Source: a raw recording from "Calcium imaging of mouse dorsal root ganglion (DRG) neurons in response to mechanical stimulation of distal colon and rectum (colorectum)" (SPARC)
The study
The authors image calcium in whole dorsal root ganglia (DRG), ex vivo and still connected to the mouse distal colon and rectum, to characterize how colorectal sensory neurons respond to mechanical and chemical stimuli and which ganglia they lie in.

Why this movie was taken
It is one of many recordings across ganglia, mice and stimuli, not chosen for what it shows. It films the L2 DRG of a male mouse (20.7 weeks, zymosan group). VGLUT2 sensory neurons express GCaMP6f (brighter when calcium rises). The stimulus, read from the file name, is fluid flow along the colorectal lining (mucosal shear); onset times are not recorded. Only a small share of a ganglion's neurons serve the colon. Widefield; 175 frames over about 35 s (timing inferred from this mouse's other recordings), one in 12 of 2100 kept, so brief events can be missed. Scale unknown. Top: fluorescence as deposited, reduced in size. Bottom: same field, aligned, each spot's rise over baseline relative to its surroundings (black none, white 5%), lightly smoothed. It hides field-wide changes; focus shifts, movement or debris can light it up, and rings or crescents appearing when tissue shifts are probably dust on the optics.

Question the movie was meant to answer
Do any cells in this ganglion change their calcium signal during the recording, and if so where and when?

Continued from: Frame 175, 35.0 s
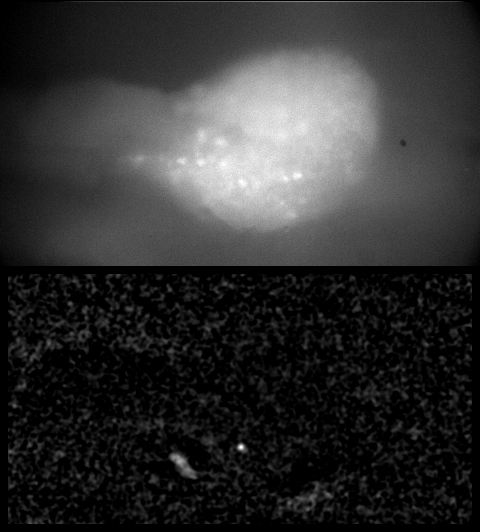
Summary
DRG neurons carry signals from the periphery to the spinal cord, and spikes reaching the soma open voltage-gated calcium channels and brighten GCaMP6f. The ganglion starts quiet, apart from a brief tissue movement near 5 s. One L2 neuron beside the taper raises its calcium in two steps from about 6.2 to 8.6 s and has largely cleared it by 13 s. A second rises weakly at 10.3–11.1 s and clears by about 13 s. Around 14 s the whole field dims and the margin begins to shift and defocus repeatedly. The second neuron lights up again by 14.9 s, plateaus, then clears between about 19 and 23 s. Its immediate neighbour builds from about 15.5 s and stays high to 35.0 s. The first neuron responds again at 20–21 s and clears by about 25 s. Rises lasting seconds suggest spike trains, with pumps and exchangers restoring calcium afterwards. The arc and the far-margin glow, with its flickering soma, follow movement and focus, and the haze over the nerve follows light changes shared with the empty bath; all are poor evidence of firing.

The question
Yes: three somata, all in the taper half, change their calcium. The first (about 6–13 s and 20–25 s) and the second (10.3–13 s and 14.9–23 s) each respond twice. The 17.3 s frame shows the second and its neighbour as compact signals; by 25.7 and 35.0 s only the neighbour remains. The neighbour's rise is also convincing: it centres beside a soma already bright at rest, which does not brighten, and it holds through many swings in position and focus. Its height and the second neuron's are lower bounds, because both reach the display's ceiling. The movie answers where and when clearly, but not why: without stimulus onset or colonic tracing, shear cannot be credited.

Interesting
1. The second neuron and its neighbour rise within a second or so, yet only one clears, and the second had already fired alone at 10–13 s. They could share an input but adapt differently, or sit together by chance. In mice with chemically induced colonic inflammation, coupling among DRG satellite glia rises, and dye coupling between neurons rises from 0.7% to about 12% (PMC4602093). Coupling here is only a guess; gap-junction block or paired recording would test it.

2. The three cells may be different afferent types. In a distension recording of this same field, the first responder also fires strongly, from about 20 to 30 s, while the second and its neighbour stay silent. In lumbosacral ganglia, muscular-mucosal afferents answer both distension and shear, and mucosal afferents shear alone (PMC6513768). The cells' behaviour fits those classes, but one trial of each and unknown stimulus times make this moderate evidence for the first cell and weak for the other two. Repeated, time-stamped trials would test it.

3. The field-wide dimming that starts near 13.7 s also occurs in the other shear recording of this ganglion, but in neither distension recording. Flow or fluid level might cause it, which would mark part of the stimulus, yet two responses precede it. The second neuron's longer response starts about a second after it, and the tug of moving tissue could itself excite axons. Confidence is low. Logged flow, colon video and a pinned nerve would test it.

